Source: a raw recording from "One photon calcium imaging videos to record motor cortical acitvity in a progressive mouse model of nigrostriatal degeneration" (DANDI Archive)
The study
The authors repeatedly image motor cortex in MitoPark mice, which progressively lose nigrostriatal dopamine neurons, and in controls at several ages, to ask how cortical activity and skilled movement relate to dopamine decline.

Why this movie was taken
It is one of many recordings in that series, not chosen for its content. This is control mouse ncb2691 (non-parkinsonian, sex not recorded) at the 20-week age point, moving freely in a reach-to-grasp session; no reach times are given. Viral CaMKII-GCaMP6f, brighter when calcium rises as a neuron fires, labels excitatory neurons in primary motor cortex (M1), listed as layer 5 corticospinal cells. A prism lens gives a side view to a head-mounted one-photon microscope. Left: fluorescence with out-of-focus glow; any blood vessels look dark. Right: same field, local dF/F from -0.4% (black) to +4.4% (white), zeroed at each pixel's 25th percentile, with field-wide changes removed; vessel edges can show through motion or width changes. Recorded at 20 Hz, 7 raw frames averaged per movie frame (about 0.35 s), so fast events are blurred. The 59.45 s excerpt comes from late in the session. No motion or bleaching correction; scale and orientation not recorded.

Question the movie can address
Which places in the field change in calcium signal, when, and do any change together or repeatedly?

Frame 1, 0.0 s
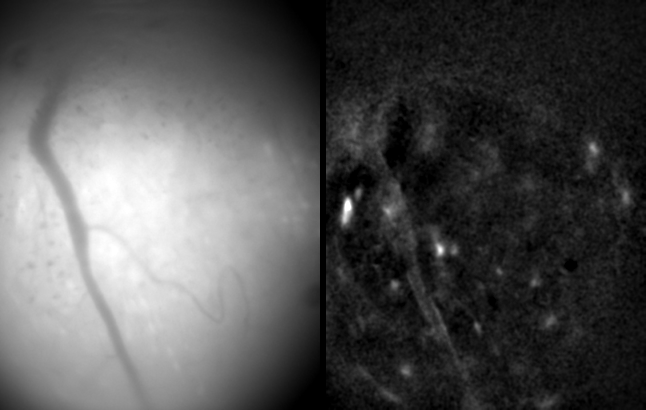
These are excitatory neurons of primary motor cortex, listed as layer 5 corticospinal cells, whose axons carry motor commands to the spinal cord. When such a cell fires, calcium enters through voltage-gated channels and GCaMP6f brightens, then fades over some hundreds of milliseconds as calcium is cleared, so each 0.35 s frame reports recent bursts rather than single spikes. A large blood vessel and a thin, winding branch supply the tissue and absorb light, appearing dark against the diffuse glow of out-of-focus cells and processes. The recording asks which cells become active, and whether they do so together or repeatedly, in a control animal whose dopamine supply should be intact.

At this moment activity is sparse. One elongated source beside the large vessel is far above its own low level, with a fainter neighbour; across the vessel, near the branch's origin, a compact source is active beside a dimmer one, and weaker spots are scattered elsewhere. Most are probably cell bodies, and the elongated one may include part of a dendrite. The pale band along the vessel more likely reflects altered blood absorption, vessel width or slight brain movement than firing. Without reach times, none of this can be tied to a movement.

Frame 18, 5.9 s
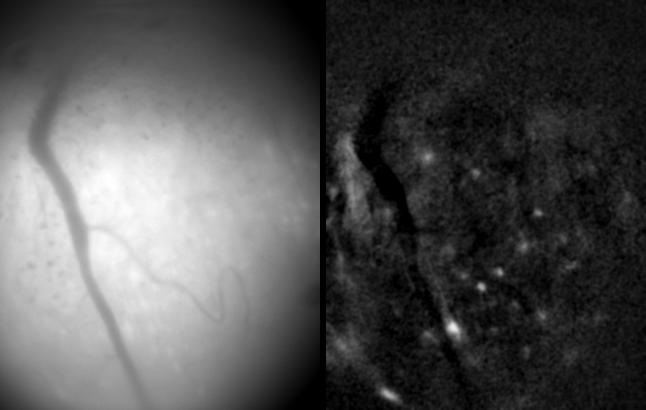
Activity passes among small, changing groups of neurons rather than spreading as a wave. The elongated source that opened the movie decays over about two seconds, probably as its firing stops and calcium is cleared. Meanwhile a neighbouring pair below the thin branch begins to brighten, and by 2.1 s it is strong alongside several nearby sources and one beside the large vessel. Most fade within a second, but one of the pair and the vessel-side source last longer. By 4.9 s a different set is active farther from the vessel, and it too has largely faded by 5.9 s. Shared input could produce such overlap, but one instance does not establish a fixed ensemble.

A source at the lower margin instead builds and stays active for several seconds, suggesting sustained or repeated firing. Another has just strengthened at the vessel's edge. The vessel itself changes from pale to dark beside a broad pale flank, supporting movement or a vascular change rather than firing there.

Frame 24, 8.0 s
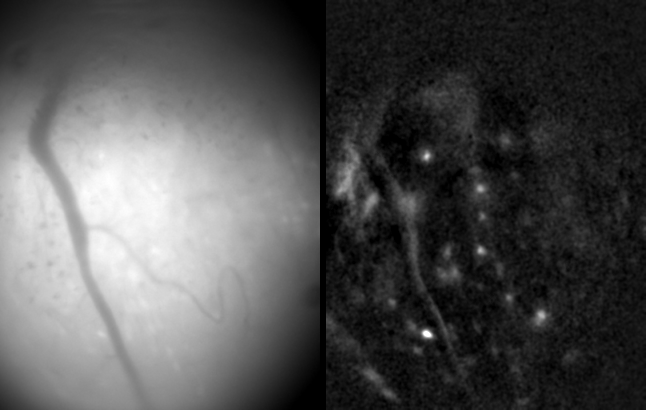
Several neurons become active almost together and then separate by how long each stays active. As the vessel-edge cell from the last note fades, a tight group on the outer side of the lower vessel brightens by 6.6 s. Most of the group fades by 8.0 s, but its strongest member persists, as do a cell near the upper vessel and one farther out beyond the thin branch. That strongest member sits exactly where the vessel-side source fired at 2–4 s, so one neuron is probably engaged twice. Continued firing probably sustains these three, because the companions show that calcium can fall faster. The overlap fits shared input but does not show that the cells are connected.

At 6.6 s the outlying cell also shows a thin process, probably a dendrite, that fades well before the cell body; calcium events also run faster in layer 5 dendrites than in somata in visual cortex (PMC6974354). By 8.0 s a new row of small sources is active between it and the upper vessel.

A fine, branching loop crossing the vessel at 7.0–7.3 s brightens while the field is nearly still, so it may be an active neurite or a capillary briefly carrying fewer red cells. The vessel's change from dark to pale at 7.7–8.0 s instead accompanies a sideways shift of the whole field.

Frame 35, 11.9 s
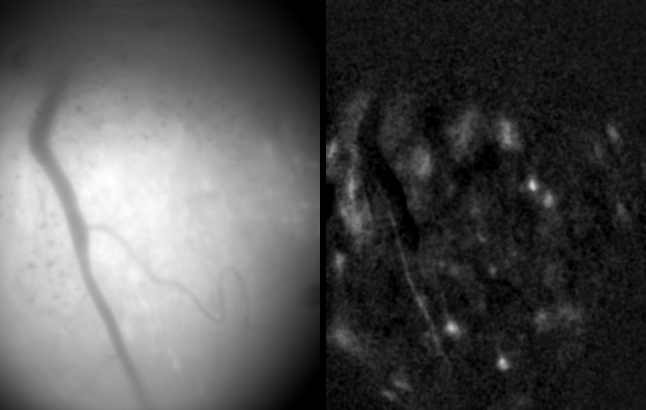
Activity keeps moving to new neurons while a few cells hold on, so the active population turns over gradually. The cell at the lower vessel weakens by 9.4 s and the one near the upper vessel falls to less than half its peak, while the outlying cell declines slowly and is still weakly active beyond 11 s. Repeated firing probably sustains it. The row of small sources collapses quickly; one member fades by 9.4 s, then reappears at the same spot at 10.5 s with a different close neighbour. That is a repeat by one source, not by the whole row.

A source farther from the vessel switches on by 9.4 s and persists through 11.9 s. A smaller neighbour joins at 11.2 s, then another beside it, while two cells on the branch side of the lower vessel become active at 11.9 s.

The hook near the vessel's bend returns along the same path at 9.4–9.8 s while the field is nearly still, so sideways movement alone does not explain it. By 11.9 s, adjacent dark and pale strips along the vessel fit the onset of a sideways shift of the tissue. The elongated glow flanking it peaks near 9.8 s and remains ambiguous.

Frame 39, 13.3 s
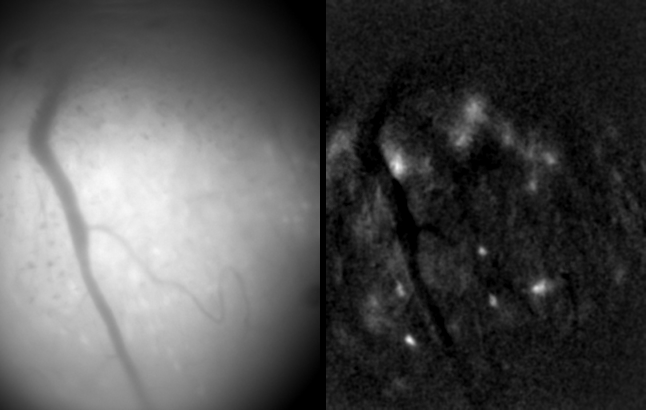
Activity passes to a new set of neurons in a staggered sequence. Of the two lower-vessel cells that had just become active at 11.9 s, the farther one loses most of its signal within about 0.7 s, consistent with a brief burst followed by calcium clearance, while the one at the vessel's edge fades more slowly, as does the pair farther out. A small source below the thin branch rises from 12.2 s and peaks at 12.6 s, then stays active at a lower level; another on the other side of the branch joins at 12.6 s and holds. On the outer side of the lower vessel, one cell strengthens from 12.9 to 13.3 s, as does a cell beside the branch's far loop. These offset onsets suggest loosely overlapping recruitment rather than one synchronous burst.

Beside the upper vessel, a compact source grows as its neighbour fades, probably a cell. From about 12.2 s the whole field is displaced sideways, brain tissue and vessel together, and by 13.3 s the vessel, the branch's origin and parts of its far loop are dark together. Tissue movement therefore explains much of this darkening, and none of it needs a neuronal change.

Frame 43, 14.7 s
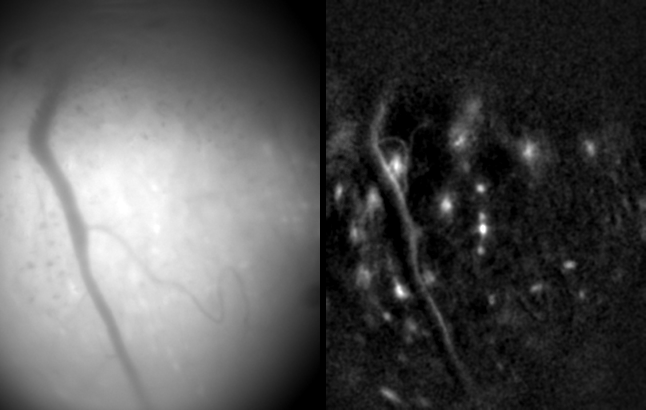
Recruitment broadens here: separate cells join within about 0.7 s as the earlier active ones decline, and the number of active sources roughly doubles between 13.3 and 14.3 s. The neuron on the outer side of the lower vessel brightens from 13.3 s and is strongest at 14.0–14.3 s, when a thin process, probably a dendrite, lights up with it. By 14.7 s the process has nearly gone while the cell body stays active, as in the outlying cell earlier. At 14.3 s a line of sources appears near the thin branch, with new cells on both sides of the vessel. The line's lowest member, active since 12.6 s, fades as a middle one peaks, so these are more likely separate cells than one dendrite. Partly shared input could explain the near-coincident onsets.

The cell beside the branch's far loop fades while a neighbour peaks at 14.3 s. The large vessel turns from dark to pale as the whole field moves back sideways past its usual position, so movement accounts for the switch. The fine loops around the upper-vessel source are strongest at 14.3 s and weaker at 14.7 s, when the displacement is largest, so they do not simply follow it; capillaries or neurites both remain possible.

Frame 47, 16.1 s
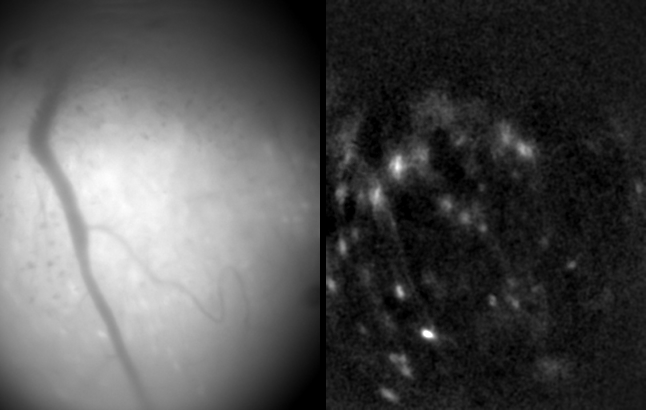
Activity shifts toward cells along the lower vessel while the line of sources near the thin branch falls silent, its strongest middle member fading last. Across the vessel, a cell brightens by 15.0 s and stays active. Lower down, a small group builds from 15.0 s, and at 15.7 s a neuron beside it flares and becomes the strongest source by 16.1 s, probably through a burst or closely spaced spikes. It lies exactly where the persistent lower-vessel cell fired at 2–4 and 7–9 s, so the same neuron is very probably active for a third time, now without most of the companions it had then. Two cells by the branch's far part peak around 15.4–15.7 s and decline. These staggered onsets again suggest overlapping recruitment.

The lower-vessel neuron that showed a process at 14.0–14.3 s dims, then brightens again at 15.7 s with a thin process extending from it. This probably reflects renewed firing with calcium entry into a dendrite, though the vessel's edge lies close by.

The upper-vessel source outlasts the pale vessel band and its loops, which strengthens the case that it is a cell rather than a moving vessel edge.

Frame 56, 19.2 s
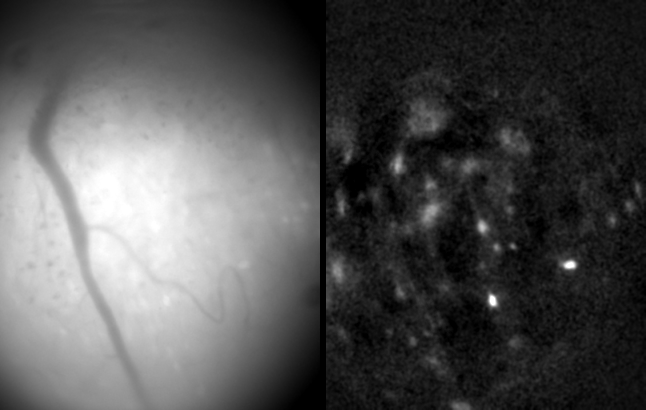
Three neurons around the thin branch now fire in quick succession while the lower-vessel cell that dominated at 16.1 s falls silent. The first, on the outer side of the branch, jumps up at 17.8 s, stays brilliant to 18.5 s and is fading by 18.9 s, probably a short burst followed by calcium clearance. A cell just below the branch strengthens from 17.8 s and is still strong at 19.2 s; one beside the far loop appears at 18.9 s and intensifies. The last two occupy the same spots as sources active at 12.6–16.1 s, so they are the same cells re-engaging, singly rather than as a fixed group.

Above the branch, a small source peaks at 16.4–16.8 s, whereas its neighbour rises only at 18.9–19.2 s. That neighbour is the cell that was strongest in the line at 14.7–15.0 s, another repeat by a single neuron.

The upper-vessel cell and a distant pair last longer, the pair waning after 18.2 s. The vessel turns pale at 17.1–17.5 s and sharply dark at 18.5 s as the whole field swings sideways in opposite directions, the second time by the largest amount so far, so movement explains the alternation. The broad glow nearby at 18.2 s remains ambiguous.

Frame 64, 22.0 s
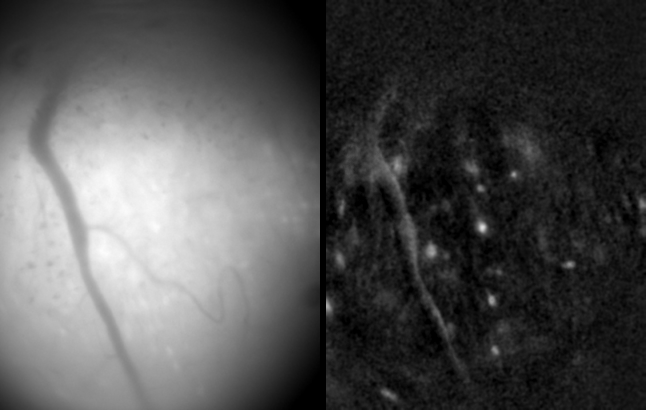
Three neurons quiet and return on nearly the same schedule. The cell below the thin branch and the one beside its far loop drop sharply after 19.6 s and are lowest at 21.0 s. The far-loop cell recovers first, from 21.3 s, and peaks at 21.7 s, while the cell below the branch follows more weakly and is strongest at 22.0 s. A neuron above the branch peaks at 19.6–19.9 s, sinks to its own low at 21.0 s and is strong again at 21.7 s. Separate bursts with calcium cleared between them would explain each cell, and the matching dip suggests a shared pause, though one episode could be chance.

In the lull, a source close to the branch and others toward the lower vessel become active at 20.6–21.0 s. Most are brief, though the lowest persists. By 22.0 s a cell strengthens near the branch's origin.

The upper-vessel cell stays active and compact while the vessel goes dark and then pale along its length, further evidence that it is a neuron. The paling at 21.7–22.0 s accompanies another sideways shift of the whole field. The hook at 19.6 s precedes it and appears while displacement is small, so it is not a product of that shift.

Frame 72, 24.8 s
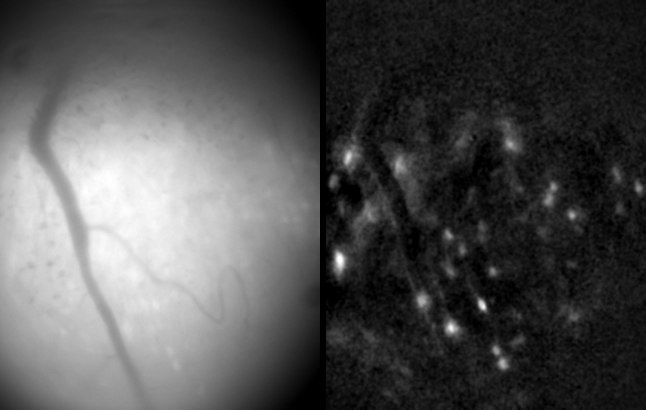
The population first thins, then recruits broadly. The neuron above the thin branch and the one near its origin fade by 23.1 s. Meanwhile the far-loop cell and the one below the branch fire together again at 23.1–23.4 s, after their joint activity near 19 and 22 s, and a cell farther out peaks at 23.8–24.1 s. On the outer side of the vessel's bend, another source rises from 22.7 s, peaks at 23.4–23.8 s and weakens. Its compact shape through the vessel's changes suggests firing, though the edge may contribute.

Between 23.8 and 24.5 s, many cells around the thin branch and lower vessel become active within about 0.7 s, among the movie's clearest near-coincident recruitments so far. Shared input to this region probably contributes, but timing is not uniform: a cell across the vessel was already rising at 23.8 s, while one below the branch becomes strong only at 24.8 s, with a thin process, perhaps a dendrite, pointing away from it. That cell lies beside the one that fired at 23.1 s, so a neighbour has taken over.

The hook returns at 23.8–24.5 s without a pale vessel and with the field almost still, so neither sideways movement nor the vessel's changes account for it.

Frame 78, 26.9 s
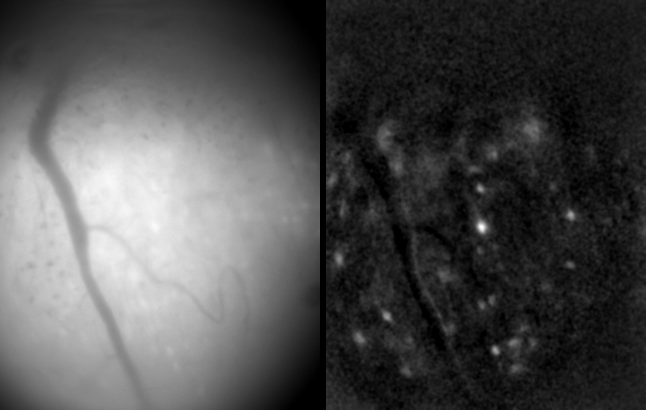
The broad recruitment breaks up as neurons switch off at different rates, suggesting shared onset without equally sustained firing. The two bright cells beside the lower vessel fade by about 25.9 s, while the cell across the vessel declines more slowly. The cell below the thin branch peaks around 25.2–25.5 s with its thin process, which is gone by 25.9 s while the cell body remains bright. This repeats the earlier pattern and supports a dendrite. A close neighbour then matches this cell as it dims. The lowest cell, at the spot that outlasted the lull at 20.6–21.0 s, keeps strengthening and is the brightest at 25.9 s, so it too is engaged twice.

Farther out, activity passes from one member of a pair at 25.2 s back to the neighbour that had fired at 23.8 s, bright again at 25.9–26.2 s. A cell above the branch, faint at 25.9 s, dominates by 26.6 s; it is the neuron that flared at 15.0, 19.9 and 21.7 s, now bursting again. A smaller source joins it at 26.9 s, as do two cells on the outer side of the lower vessel.

The vessel's pale flank switches sides between 25.9 and 26.9 s as the whole field swings sideways, so movement rather than widening explains it.

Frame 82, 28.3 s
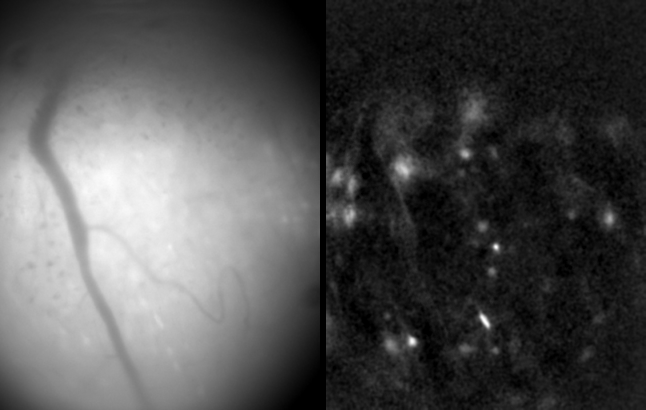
Firing passes to new cells around the thin branch while the vessel disturbance subsides. The neuron that dominated above the branch is fading by 27.3 s and stays dim, consistent with a brief burst and calcium clearance. A close neighbour joins it at 27.3–27.6 s, then a compact source just beyond them brightens at 28.0–28.3 s. A cell higher up rises more slowly, peaks at 28.0 s and is fading by 28.3 s. On the outer side of the lower vessel, one cell falls silent as another strengthens.

Below the branch, an elongated source, probably a soma with part of a dendrite, goes from faint at 28.0 s to the strongest signal at 28.3 s, suggesting closely spaced spikes.

The source at the vessel's bend keeps brightening after the hook beside it, seen at 28.0 s, disappears, favouring firing there. It lies on the branch side of the vessel, about one cell width from the long-lasting upper-vessel cell and across the vessel from the cell active at 23.4–23.8 s, so it is probably a neighbour of the former. Several sources across the upper vessel brighten together at 28.3 s; shared input could explain this, but earlier streaking there leaves movement possible.

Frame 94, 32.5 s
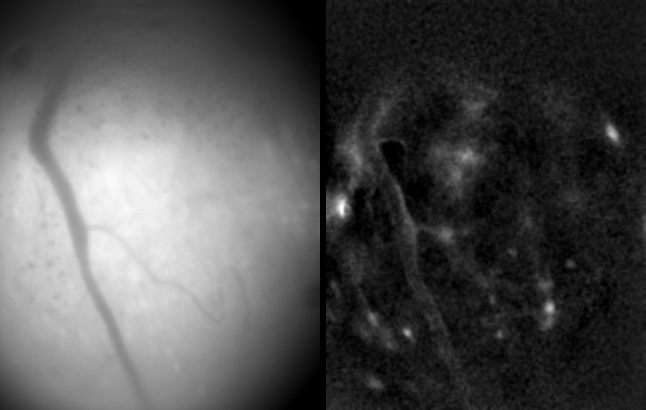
Firing moves stepwise among neighbouring neurons below the thin branch while longer-lasting activity builds elsewhere. The elongated cell and the neuron across the lower vessel stay strong at 29.0 s and decline together by 29.7 s. A close pair nearer the branch then flares at 30.1–30.4 s and falls by 31.1 s, while the cell just below it and the far-loop cell become bright together, strongest around 30.8–31.1 s, and fade by 32.2 s; they are the two that fired together at 19 and 23 s. So even close neighbours do not switch off together. A group on the outer side of the lower vessel also strengthens over 30.4–31.1 s. Activity is sparse at 31.8 s. By 32.5 s another loop-side source, a distant cell and an elongated source on the outer side of the upper vessel dominate; the last lies beside the one that opened the movie.

The bend source dims gradually, to about half by 29.7 s, and goes on fading over the next second, as expected if a cell stopped firing and cleared calcium. The hook appears partway through this decline and by 32.5 s rims a dark patch; its cause remains open. The pale vessel beside a dark flank at 29.0 and 30.4 s accompanies sideways shifts of the whole field.

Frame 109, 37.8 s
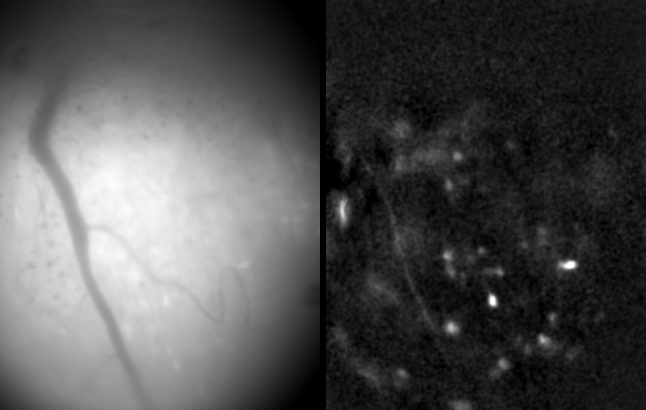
Two neurons now burst, quiet and burst again on similar schedules: one below the thin branch and one beside its far loop. They rise together from 32.9 s, are strong at 33.6–33.9 s, peak together again at 36.7 s and are strong once more at 37.8 s, with the loop-side cell bright enough to stand out in the unprocessed fluorescence. Repeated shared input could explain this, but they are not locked together: the cell below the branch is faint at 35.0 s and recovers by 35.7 s, while its partner keeps declining and reaches its low only at 36.0 s. They sit at the same positions as the pair that fired together near 19, 23 and 31 s.

Between their peaks, a two-lobed source just above the lower cell, probably two adjoining neurons, peaks at 35.3–36.0 s and fades; the same spot fired at 21 and 30 s. Another cell near the branch peaks at 37.1 s, while one beside the lower vessel joins at 36.0 s and holds.

The elongated source on the outer side of the upper vessel stays active throughout and is strongest around 36.0 s, when the vessel disturbance is weak, favouring sustained firing. The distant cell dies away.

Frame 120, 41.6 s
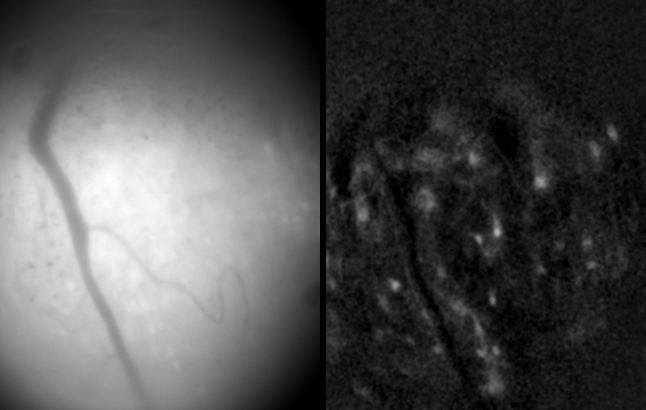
The two neurons that were strong together at 37.8 s peak together until 38.5 s and then separate, so any drive they share does not set how long each fires. The loop-side cell has lost much of its signal by 39.2 s, while the one below the thin branch is at its strongest then, persists weaker to 40.9 s and nearly fades by 42.0 s. Repeated firing probably sustains it after its partner quiets.

Activity meanwhile moves outward: one distant cell appears by 39.9 s and a neighbour joins by 40.9 s, while a group near the lowest part of the vessel gradually strengthens. By 41.6 s two close sources above the branch are active, one elongated, perhaps a soma with part of a dendrite.

The bend source flares at 38.5–39.2 s as a compact spot while the field is nearly still, at the exact site of the upper-vessel cell that was active from 13 to 21 s, so that neuron has probably fired again. It dims as the hook and pale vessel return at 39.9 s. The source on the outer side of the upper vessel finally wanes. Compact spots along the lower vessel may be cells, but the pale flank around them probably reflects movement.

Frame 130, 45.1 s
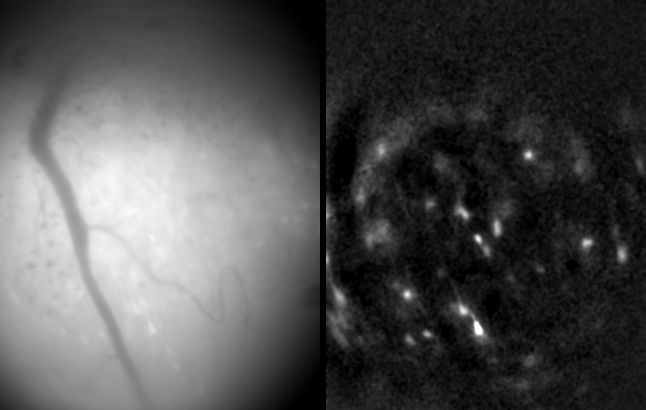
The population falls nearly silent, then re-engages broadly, with some of the same neurons returning. By 42.3 s almost every cell active at 41.6 s has dimmed. One neuron on the outer side of the lower vessel flares nearly alone at 42.7–43.0 s, dips at 43.7–44.1 s and flares again at 44.4 s, so the lull is not simply lost sensitivity. It occupies the same spot as the cell that dominated at 8 and 16 s, and two closely spaced bursts probably explain its double peak.

By 44.1 s many sources brighten within about 0.7 s, including the same two above the thin branch that were active at 41.6 s. They are strong together at 44.4–44.8 s, and a new neighbour joins by 45.1 s. This repeated pairing fits shared input, though two episodes do not show a fixed ensemble. Distant cells also join, the farthest strengthening only at 45.1 s.

A source beside the lower vessel returns to its 41.6 s position and becomes strongest at 45.1 s, with an adjoining source and a thin process, probably a dendrite. It stands out in the unprocessed fluorescence, strengthening my earlier tentative reading of a cell there. The arc around the vessel's bend remains ambiguous.

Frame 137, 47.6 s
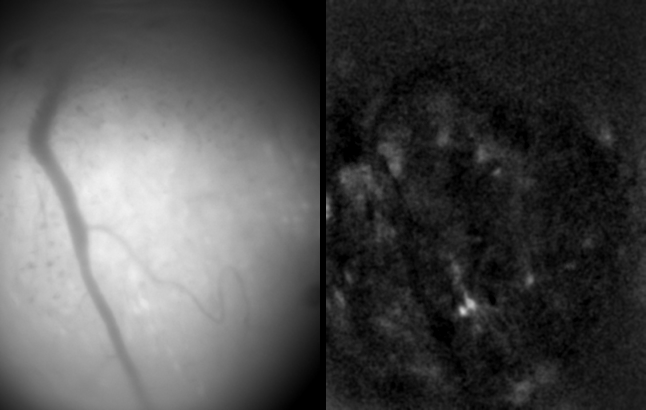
The broad recruitment collapses to a small focus between the thin branch and the lower vessel. The cells above the branch fade together from 45.5 to 46.2 s and are nearly silent by 46.9 s, probably as firing stops and calcium is cleared. Their shared decline repeats their shared rise, supporting common input. Two cells far across the lower vessel outlast them, strongest around 45.8–46.2 s, and one cell higher above the branch appears alone at 46.9 s, then fades.

Beside the lower vessel, the dominant neuron dims steadily while its adjoining source persists and flares at 47.2 s. This independent timing favours two neurons rather than one soma and its dendrite. By 47.6 s a third source touches the second, and a hazy streak, perhaps a dendrite or another cell, extends toward the branch.

The arc at the vessel's bend breaks into broad pale patches as the vessel darkens, comes nearly level with its surroundings, then darkens again, favouring movement or a vascular change there.

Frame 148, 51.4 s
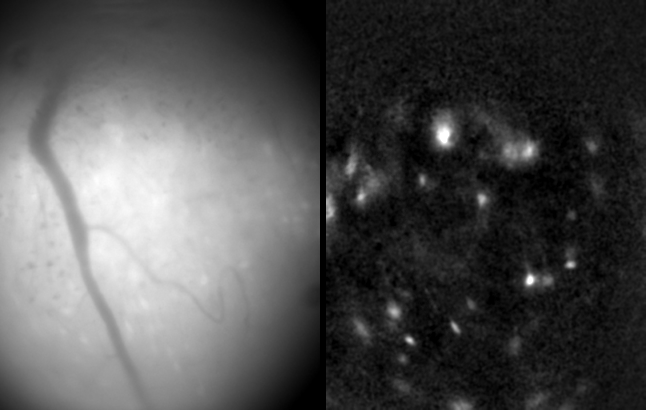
Activity spreads from one small focus to a wide, staggered recruitment. Between the thin branch and lower vessel, the third source that had just appeared at 47.6 s takes over at 47.9–48.3 s while the one it touches dims. Its thin process dims with it by 49.0 s and is visible, shorter, when the cell brightens again at 49.7 s, so the hazy streak is more likely its dendrite than another cell. Renewed firing probably drives the rebound.

A cell near the upper vessel, on the branch side, builds over about three seconds and is strongest at 51.4 s, suggesting accumulating or accelerating firing. Two elongated sources flanking the lower vessel overlap but do not start together: the outer one is bright by 50.0 s, the branch-side one only from 50.4 s. Both are strong at 50.7–51.1 s and weaker at 51.4 s, which still allows partly shared input. By the far loop, the cell that has fired repeatedly is strong from 50.0 to 51.1 s, joined and then overtaken by a neighbour at 51.4 s.

The bend source brightens at 47.9–48.3 s, close to the upper-vessel cell's site, before the hook and pale vessel appear at 48.6–49.0 s. A shifting edge could contribute, but the field moves little at the source's peak, so firing remains plausible there.

